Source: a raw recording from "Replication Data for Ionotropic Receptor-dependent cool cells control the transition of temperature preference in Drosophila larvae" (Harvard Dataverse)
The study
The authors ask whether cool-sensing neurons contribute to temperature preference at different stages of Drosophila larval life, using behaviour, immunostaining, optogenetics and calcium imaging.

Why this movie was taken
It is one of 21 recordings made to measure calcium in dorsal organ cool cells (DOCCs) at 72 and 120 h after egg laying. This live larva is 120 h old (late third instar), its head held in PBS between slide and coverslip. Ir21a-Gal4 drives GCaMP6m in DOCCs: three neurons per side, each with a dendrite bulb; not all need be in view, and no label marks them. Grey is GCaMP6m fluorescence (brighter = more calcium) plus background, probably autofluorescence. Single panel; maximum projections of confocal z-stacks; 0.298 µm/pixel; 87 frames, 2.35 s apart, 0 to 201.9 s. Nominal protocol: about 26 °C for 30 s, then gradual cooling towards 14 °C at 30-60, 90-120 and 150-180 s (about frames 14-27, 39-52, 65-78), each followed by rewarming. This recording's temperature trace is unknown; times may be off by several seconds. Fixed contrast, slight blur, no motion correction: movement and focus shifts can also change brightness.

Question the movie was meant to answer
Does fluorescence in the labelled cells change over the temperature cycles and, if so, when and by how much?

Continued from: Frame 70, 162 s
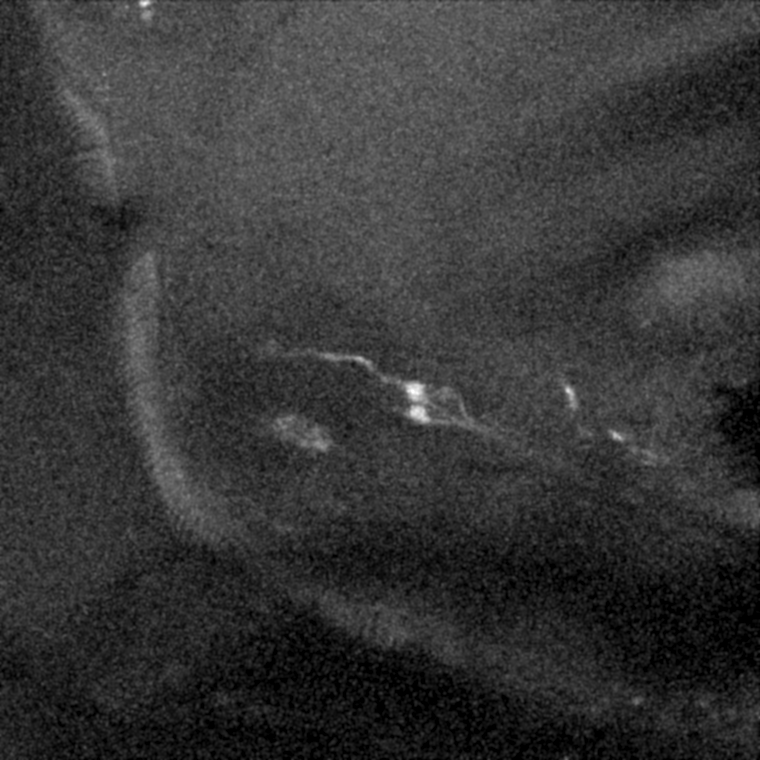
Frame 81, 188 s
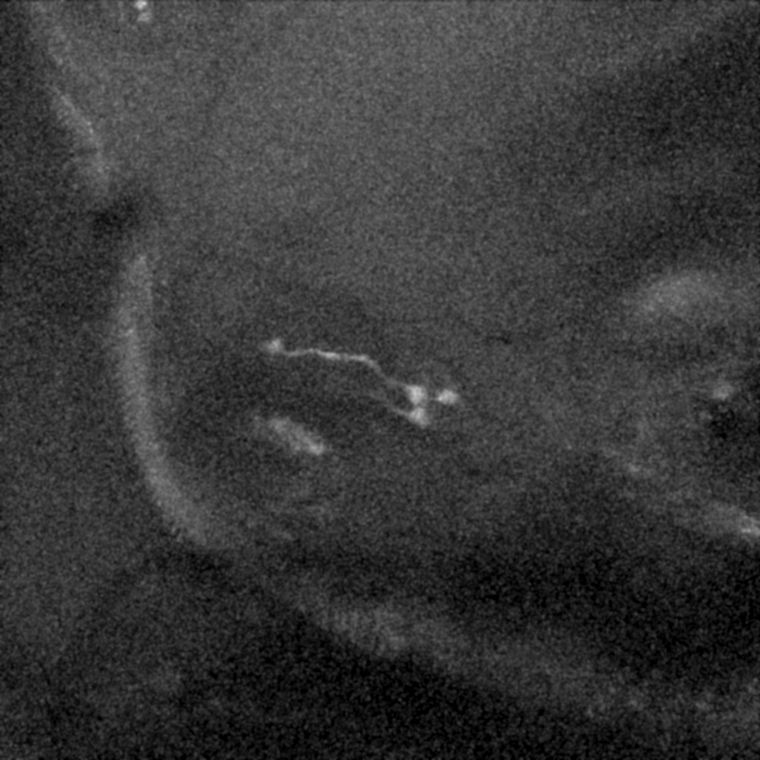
The DOCCs hold a gradually sagging third response through the nominal cooling and begin to lose calcium in earnest after 183 s. The upper front soma declines by roughly 15% and the lower by about 10% between 162 and 181 s, then both drop more steeply to 188 s. The slow phase suggests adaptation, and the steep phase loss of Ir-receptor drive on rewarming. The axons vanish and the partner's dendrite reappears as the front margin shifts outward, so focus contributes.

The third soma stays a dim ring through 176 s, begins to brighten at 178 s and doubles by 181 s, the same late phase as in both earlier cycles. Its arching process is resolved while the soma is dim, so it was not simply out of view, which favours a delayed calcium rise, perhaps needing stronger cooling as a B-type cell would. Its position behind the others does not match the usually foremost B-type cell (PMC11459462). The streaks deeper in the head, which are not part of the DOCC axons, fade from about 174 s as the dendrite bulb emerges, and the arch itself is gone by 188 s. Focal planes sweeping through the head could therefore still exaggerate the rise, so a late-responding cell is likely but unproven.

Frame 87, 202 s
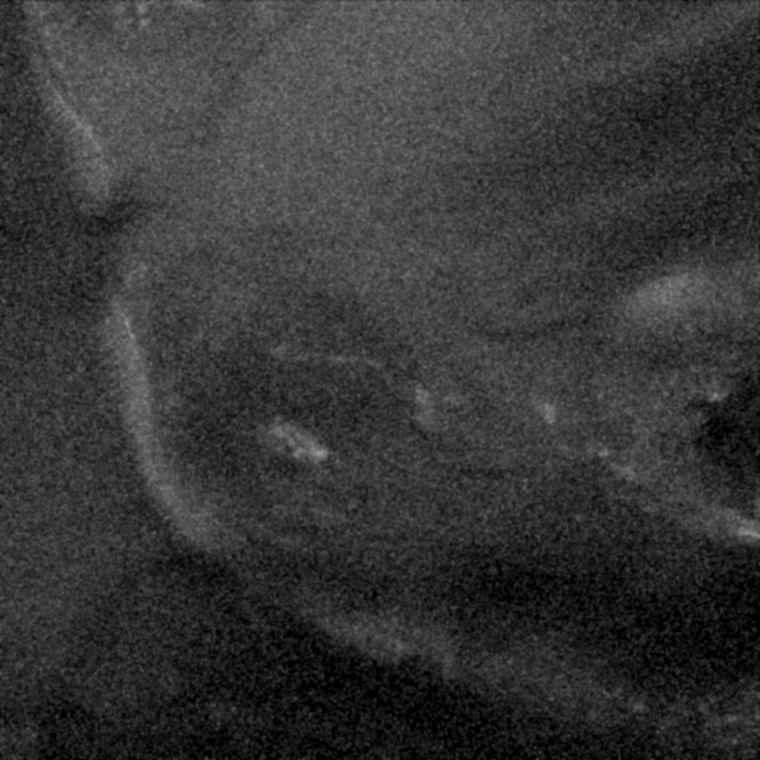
The DOCCs end their third response and return toward rest: calcium has now risen and fallen with all three nominal cycles. The three somata fall nearly together, reaching half at about 188-189 s; the third is mostly gone by 193 s, while the front two fade on and are only faint by 202 s. The elongated patch keeps its brightness and the somata hardly move. As before, the steep fall lags the nominal turn by several seconds, fitting loss of Ir-receptor drive followed by calcium clearance and GCaMP6m decay.

The front somata end at roughly half their initial warm-hold brightness, as they did before the third response. The patch has faded only slightly, so calcium may now lie below its starting level, though a changed focal depth or indicator bleaching could contribute.

The third soma dims while the dendrite bulb is still distinct, so its fall is probably largely a real calcium drop. Rising late would suit a cell needing stronger cooling, but focus still clouds its onset.

The bulb again outlasts the somata, by about 8 s at half-height, and nearly vanishes by 202 s. A streak deeper in the head, off the course of the DOCC axons, re-emerges from about 197 s, so focus likely contributes to that last loss.

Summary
The DOCCs are peripheral cool sensors. In earlier work, cooling raised their calcium through Ir21a, Ir25a and Ir93a, and warming lowered it. Here a cluster of three bipolar neurons becomes recognisable: somata, forward dendrites, one clear bulb, and axons converging toward the brain.

Calcium is steady at 0-28 s, and the axons brighten first at 31 s. The front two somata then jump together at 31-33 s, stay bright through the nominal cooling, and fall mainly from about 66 to 80 s. They respond again at 92-94 s and fall by 141 s, then again at 153-157 s and fall by 202 s. Each rise takes one or two frames. Each steep fall lags nominal rewarming by several seconds and takes about ten seconds or more, probably combining temperature lag, calcium clearance and GCaMP6m decay. Within a cooling the response sags, most clearly in the lower soma in cycle two and in both in cycle three. The third soma peaks late each time, at about 59, 120 and 181 s. The elongated patch never follows these cycles, so it is probably not a responding part of the DOCCs.

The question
Yes for whether and when; how much is answered partly. Fluorescence rises and falls three times, near each nominal cooling and rewarming. Onsets in the somata fall between frames 14-15, 40-41 and 66-67 (31-33, 92-94 and 153-155 s). The first response (35 s, frame 16; still high at 68 s, frame 30) follows a warm-hold level (frames 1-13) that is not the lowest: before the third cooling the front somata are at half of it or less, and they end at about half (202 s, frame 87). The first rise is at least 2.6-fold in the upper and 3.9-fold in the lower soma, both limited by display saturation. The third is not saturated, about five- to sixfold above the preceding trough in the upper soma. Its peak is lower than either earlier one, so responses weaken by the third cycle, through adaptation, bleaching or focus. These ratios assume the stated display gamma and a local background. Without the temperature trace, threshold and lag are unknown. Focus shifts confound the third soma and bulb most.

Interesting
1. Recruitment is probably staggered. The front pair rise within one image stack of each other, but the third soma peaks about 24-26 s later in all three cycles. Two fast A-type cells and one slower B-type cell are known (PMC11459462), and two 72 h larvae of this experiment also show a late third cell, delayed by about 15 s at most. Against this, the B-type cell is usually foremost, whereas this one lies behind the pair, and its final jump coincides with a focus shift in each cycle. I am confident of the timing, moderately of a real delay, and unsure of the identity. Fast volumetric imaging with a calcium-independent red marker and stepped cooling would test this.

2. The dendrite bulb outlasts the somata in all three declines, by about 8-10 s at half-height. Another 120 h larva shows the same order with a shorter gap, so focus alone is an unlikely explanation. Calcium may clear more slowly at the sensory ending, or residual Ir-receptor current may persist there. Confidence is moderate for the order, low for the cause. Ratiometric imaging of bulb and soma, with Ir mutants as controls, would help.

3. The front somata fall below their starting level between responses. Another 120 h larva does this more strongly while its responses still reach saturation, which argues against bleaching alone. At 26 °C the A-type cells may be partly active at the start, and rewarming may overshoot or leave them adapted. Confidence is moderate; the temperature trace would decide.

4. The head retracts just after the first and third calcium rises (about 15 µm at 33-40 s, about 3 µm at 157-162 s). This could be a cool-evoked withdrawal, a direct thermal effect on muscle, or stage drift. Confidence is low: it also retracted at 2-5 s, and cycle two showed almost none at onset. Silencing DOCCs, or activating them optogenetically at constant temperature, would separate these.

